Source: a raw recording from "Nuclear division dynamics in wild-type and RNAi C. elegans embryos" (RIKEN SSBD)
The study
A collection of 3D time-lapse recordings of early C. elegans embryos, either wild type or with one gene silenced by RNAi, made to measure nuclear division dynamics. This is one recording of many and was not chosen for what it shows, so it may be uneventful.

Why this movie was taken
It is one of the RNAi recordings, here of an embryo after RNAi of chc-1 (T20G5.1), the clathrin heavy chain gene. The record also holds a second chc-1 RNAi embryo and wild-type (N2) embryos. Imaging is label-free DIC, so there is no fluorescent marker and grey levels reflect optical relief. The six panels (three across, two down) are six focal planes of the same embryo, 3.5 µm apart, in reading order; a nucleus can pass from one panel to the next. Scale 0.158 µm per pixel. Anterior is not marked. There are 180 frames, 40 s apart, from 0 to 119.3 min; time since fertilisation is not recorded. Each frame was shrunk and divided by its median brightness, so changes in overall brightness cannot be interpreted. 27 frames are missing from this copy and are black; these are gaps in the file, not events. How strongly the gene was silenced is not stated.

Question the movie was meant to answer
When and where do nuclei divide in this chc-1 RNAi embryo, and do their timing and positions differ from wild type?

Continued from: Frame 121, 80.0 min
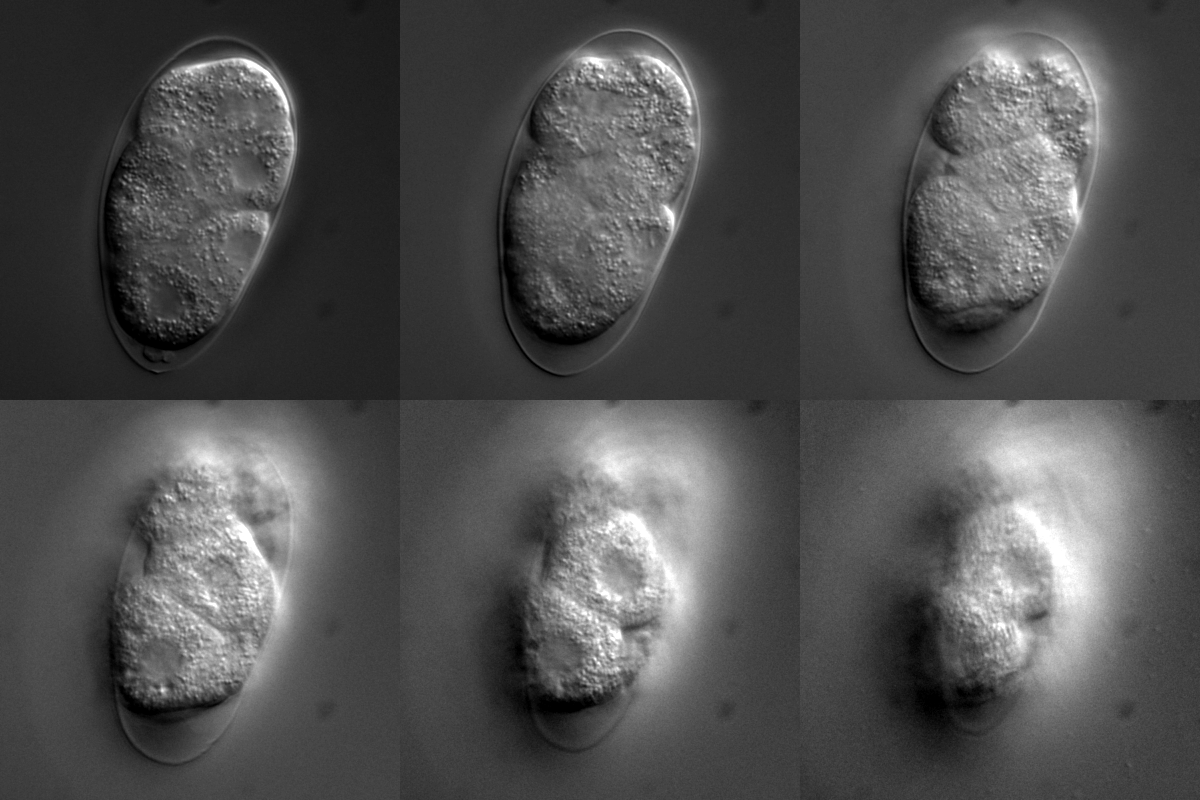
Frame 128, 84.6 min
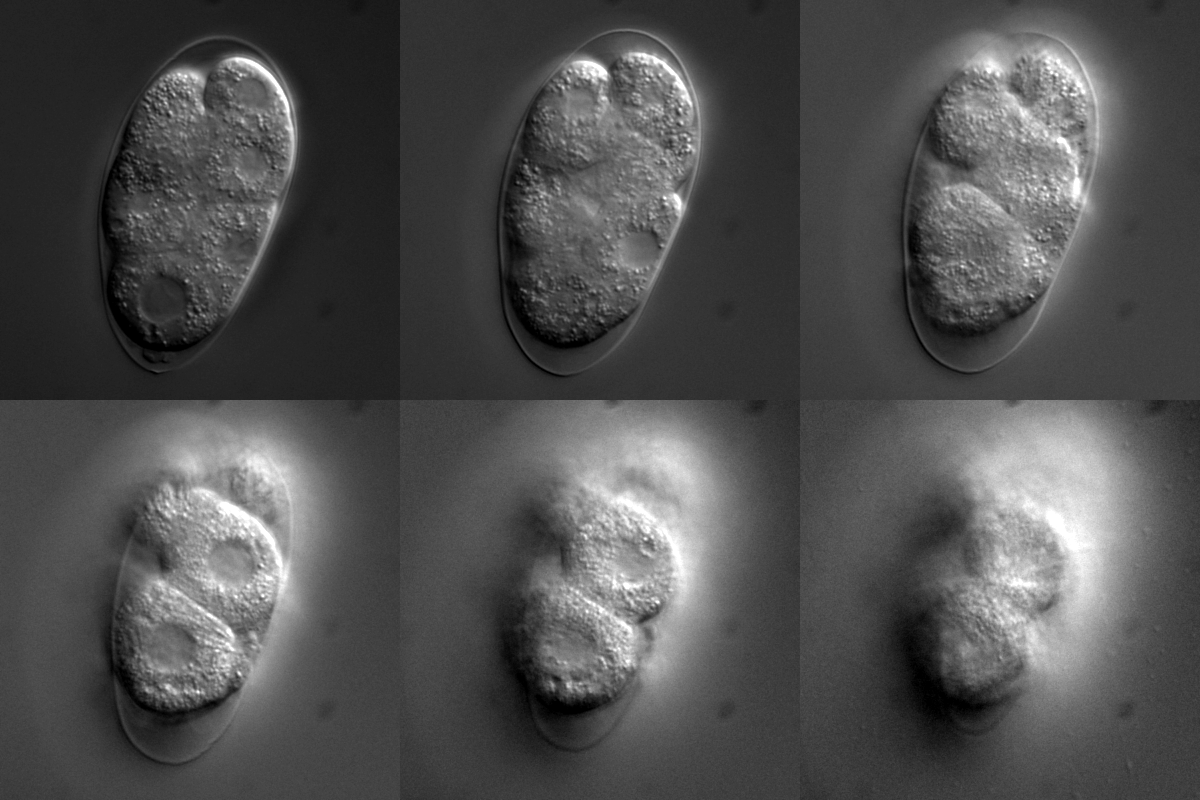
P2 has completed its division, giving the embryo its probable eight-cell set. The shallow posterior indentation becomes a deep cleft between 80.6 and 81.3 min, confirming cytokinesis. By 84.6 min a smooth disc lies in each lobe, one in the first plane and the other in the second, so both daughters are rebuilding nuclei. The lobe on the clefted flank looks smaller and is probably P3, with C opposite.

The mid-flank cleft left by EMS flattens, while discs persist on both sides. Their sequence, from P3 to one cell and then the next, fits E and MS, as in wild type. Cortical relaxation and adhesion probably broadened the contact between these sisters.

Three AB-type nuclei are now large, one near the anterior in the first plane and two deeper. The more posterior deep nucleus moves up about one plane. None has clearly lost its envelope, so the next AB division has not visibly begun.

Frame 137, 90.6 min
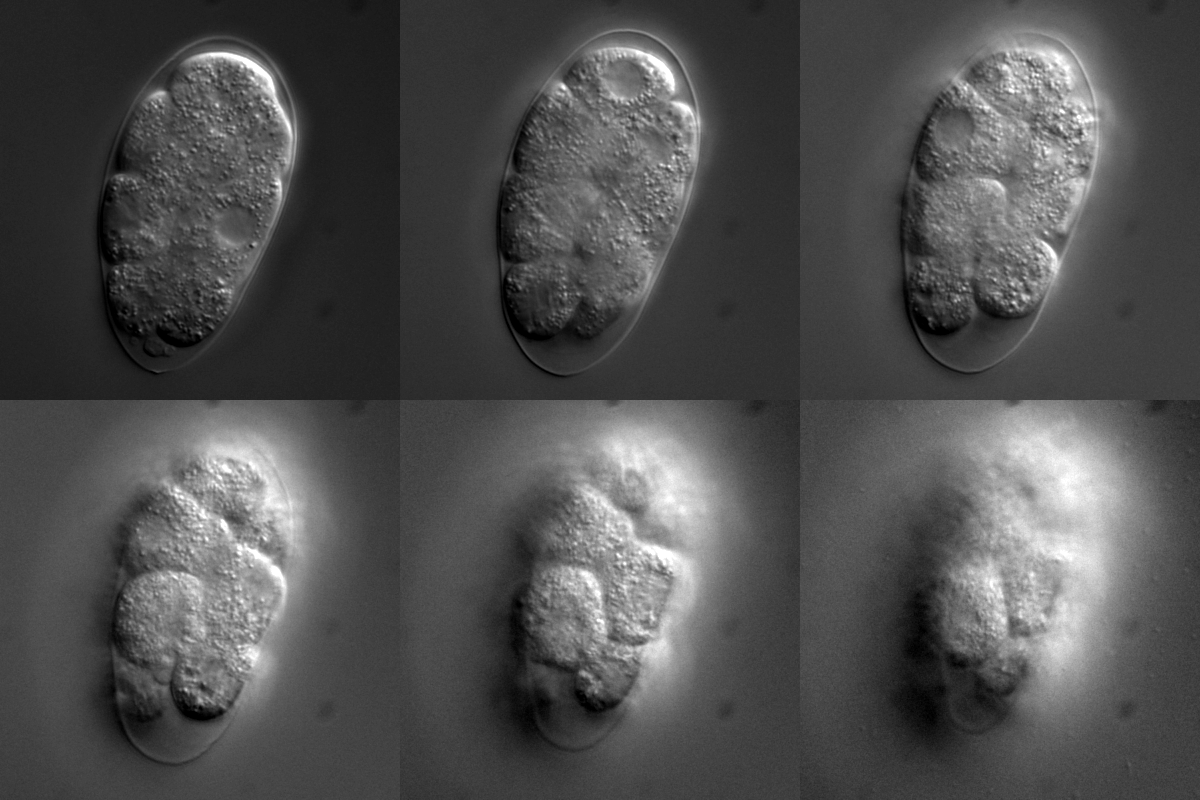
The AB granddaughters have entered their next division, taking the embryo toward a probable 12 cells. Envelope breakdown probably falls around 86-88 min: the deep anterior nucleus is softened but visible at 86.6 min, then replaced by fine streaks, probably spindle or aster microtubules, as its cell lengthens obliquely at 88.6 min. A waist pinches at 89.3 min, and by 90.6 min two rounded cells appear separated. The superficial anterior cell has also lost its nucleus, and its territory is newly cleft. The more posterior deep AB cell has lost its disc and elongated toward one flank, probably dividing too, though its furrow is unclear. The fourth AB cell, on the flank opposite MS, has a disc at 86.6 min that is only a broad granule-poor area by 88.6 min, so all four enter mitosis within about two minutes.

P3, C and probable MS keep clear nuclei, while E's is faint. AB-first timing and near-synchrony thus persist after chc-1 RNAi, about 19-20 min after the previous AB cytokineses.

P3 spreads over the posterior pole, displacing C along the flank. Both nuclei sit about one plane deeper, probably carried by dividing AB cells pushing within the shell.

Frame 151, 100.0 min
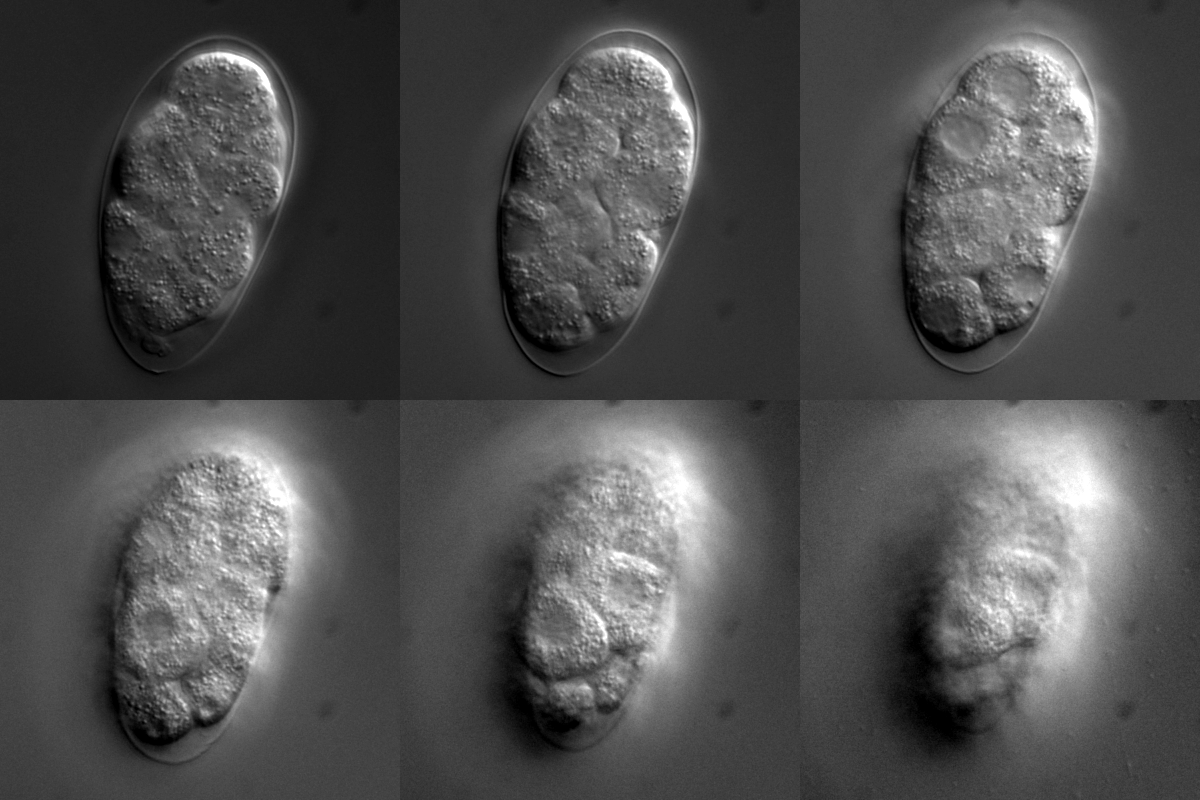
The AB descendants have returned to interphase, and the probable MS cell is now entering mitosis, the next lineage step in wild type. In deeper planes, a nuclear disc appears beside one cell's outer boundary by 94.0 min and lies more centrally by 98.6 min. Its rounded neighbour regains a clear disc by about 96.6 min. The cell at the anterior pole and one on the flank also show discs by 97.3 min. These cells flatten together as mitotic rounding ends, supporting completed AB division, although all eight daughters cannot be counted.

MS's nucleus enlarges and stays clear through 95.3 min, then blurs and is only a pale area by 98.6 min. Envelope breakdown around 96-98 min is likely, though tilting could hide it. No MS furrow is certain yet.

The other posterior cells wait. Three smooth nuclei lie together in the posterior third plane at 100.0 min: probable P3 at the pole, C beside it, and a smaller cell on the flank, tentatively E. In wild type E divides at about the same time as MS (inferred from cycle lengths in PMC4152275), so this cell is either late or wrongly identified. These posterior nuclei sit about one plane deeper than at 93 min, probably through repacking or slight rolling. AB-before-MS order persists after chc-1 RNAi.

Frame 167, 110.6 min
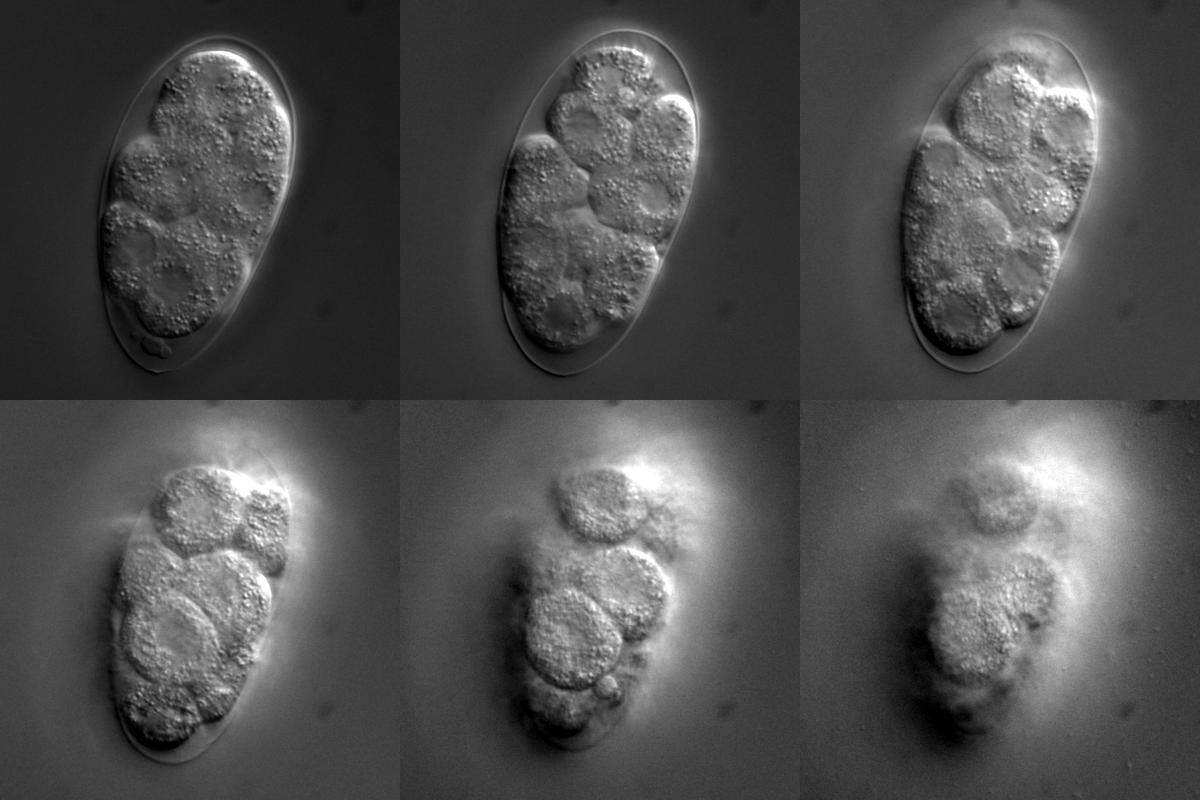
The MS and C cells have divided, and the AB descendants are now leaving interphase for their next division, probably toward 16 AB cells. MS's territory rounds up and is cut off along the flank at about 101 min, and a daughter disc appears there by 102.6 min. C's nucleus, clear through 101.3 min, is lost by 103.3 min; a cleft crosses its flank at 104-105 min, and two discs lie on either side by about 107 min. C therefore divides about 23 min after its birth and behind MS, as in wild type.

Probable P3, at the posterior pole, loses its disc around 108-109 min. By 110.6 min a thin superficial cell caps the pole, and a rounded cell beneath it reaches the deepest planes and withdraws from the shell. A smooth area in each suggests division across the focal planes, into probable P4 and D. The smaller flank cell, tentatively E, still keeps its nucleus.

In the deep AB pair, the larger cell's nucleus is clear through 107.3 min and a broad, rimless area by 110.6 min. Envelope breakdown is likely around 108-110 min, about 20 min after the previous AB cytokineses. The anterior-pole AB cell and one on its flank keep nuclei, so entry is not simultaneous. The embryo becomes strongly lobed as cells round, probably because mitotic cortical tension rises and contacts shrink.

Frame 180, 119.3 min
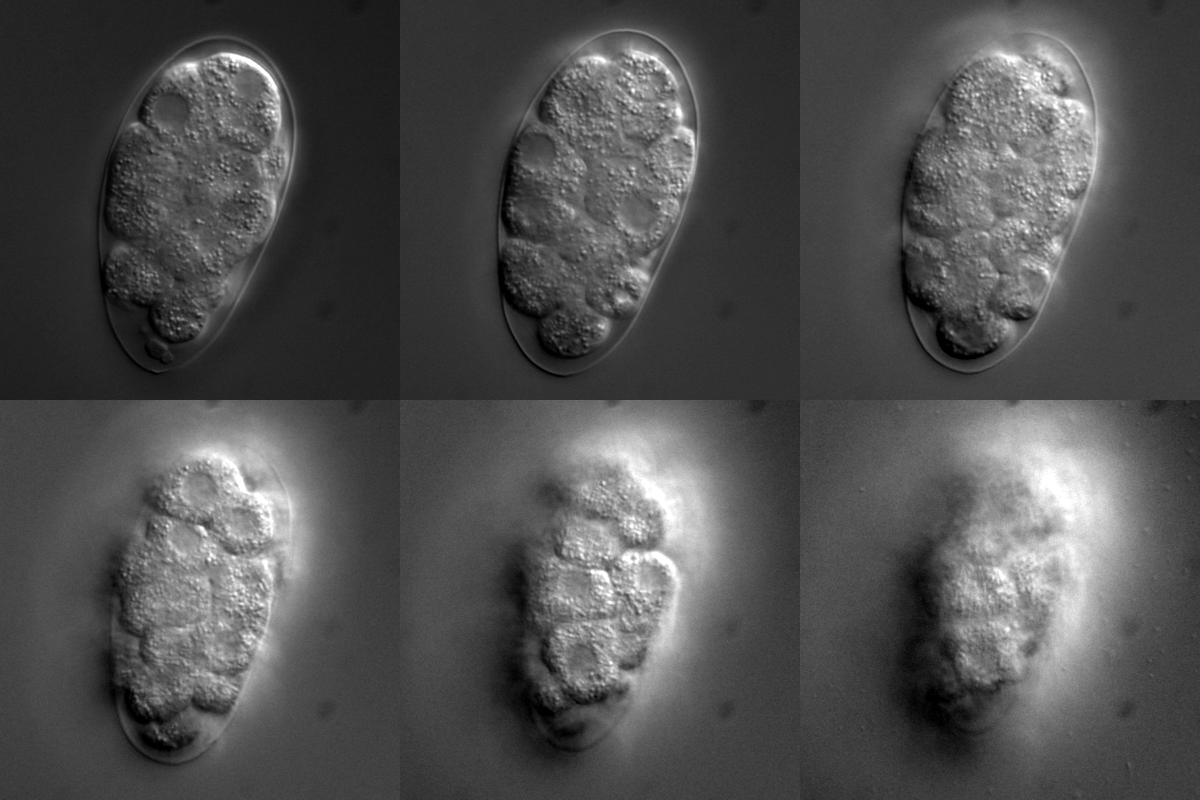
The AB descendants have divided again and are rebuilding nuclei, bringing the AB lineage close to a probable 16 cells. The larger deep AB cell elongates and pinches at 112.0 min, separates by 112.6 min, and its daughters regain discs by 116.6 min. A small cell appears beside its neighbour by 114 min, probably from that cell's division. The anterior-pole cell, next to the polar bodies, loses its disc by about 114-115 min and narrows, and a small rounded cell protrudes there by 117-119 min; it is an AB descendant dividing last. Outlines then flatten into straight contacts as mitotic tension falls and adhesion spreads them.

AB cytokineses at about 53, 70, 90 and 113-117 min show gradual cycle lengthening, as in wild type.

At the posterior pole, both probable P3 daughters rebuild nuclei by about 117 min, the superficial one near the first plane and the other deep. The flank cell tentatively called E finally loses its nucleus at about 113-114 min, and new outlines and a disc beside the deep pole cell at 119.3 min suggest it has divided. A C daughter and probably an MS daughter keep clear nuclei throughout, so lineages remain asynchronous. The recording ends with divisions proceeding after chc-1 RNAi.

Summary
Each nuclear cycle couples envelope breakdown, spindle pulling on the cortex and ring contraction, with polarity making sister cells differ. The zygote formed two pronuclei by about 12 min. Pseudocleavage peaked around 18-20 min, and the pronuclei met at 22.0-22.7 min in the probable posterior half. They turned from about 25 min, after their furrow had relaxed. Envelope breakdown at about 27-28 min led to cytokinesis at 32-34 min.

The larger AB divided around 52-53 min, skewing along P1, which followed about 2-3 min later. Four interphase cells were packed in a tilted rhomboid by 62 min. The AB daughters divided almost together near 70 min, EMS at about 75-76 min, and P2 at about 80-81 min. Later AB divisions fell near 90 and 112-117 min, with probable MS at about 101, C at about 104 and P3 at about 110 min between them. Between divisions, nuclei reformed and swelled, and cells flattened together. Confined spindles probably also rolled the embryo inside its shell.

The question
The movie answers this partly. It shows when and roughly where nuclei divide through eight cells: zygotic division at 26.7-34 min, AB at 46.7-52.7 and P1 at about 52-58. Successive AB cytokineses, about 17, 20 and 22 min apart, stay ahead of EMS and P2. The zygotic nuclei were last seen about 40% of the cell length from the posterior end, and AB came out larger than P1.

After eight cells, identities are tentative, and missing frames blur some times. Comparison with the dataset's four N2 recordings is limited. The P1 nucleus follows the same path: it nears the posterior cortex (17-18% of egg length here, 14-20% in N2) and returns before mitosis. Those recordings begin around zygotic mitosis, so pronuclear behaviour cannot be compared. From distinct daughter nuclei to loss of AB's, this embryo took about 13 min against roughly 9-11 min in three N2 embryos. Temperature and knockdown strength are not stated, so one slower embryo does not show a chc-1 effect. Order and asymmetry resemble wild type, with one possible exception below.

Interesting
1. The joining pronuclei made a rapid depth excursion, sinking as much as four planes (about 14 µm) at 21.3-22.7 min and rising back by 24.0 min. Published work reports excess centrosome movement after chc-1 RNAi, attributed to a less rigid actomyosin cortex. Cell rolling or cytoplasmic flow as the furrow relaxed could also explain it, so confidence is low to moderate. Tracking tagged centrosomes and cortical landmarks in N2 and RNAi embryos would separate these.

2. A small flank cell between probable P3 and MS kept its nucleus until about 113-114 min, some 13 min after MS divided. By position it should be E, which in wild type divides at about the same time as MS (inferred from cycle lengths in PMC4152275). The late nuclear loss is fairly clear; the identity is not, so confidence is low. Lineage tracing with a histone marker and an endoderm reporter, such as end-1, would test whether E is delayed or misnamed.

3. The pseudocleavage furrow was oblique and nearly as deep as cytokinesis at 18 min, sliding anteriorly as the axis aligned. This suggests that substantial contractility remained, either because clathrin is dispensable here or because silencing was weak. Depth is fairly certain, cause is not. Imaging NMY-2 flow, measuring cortical tension by laser ablation and quantifying CHC-1 would help.

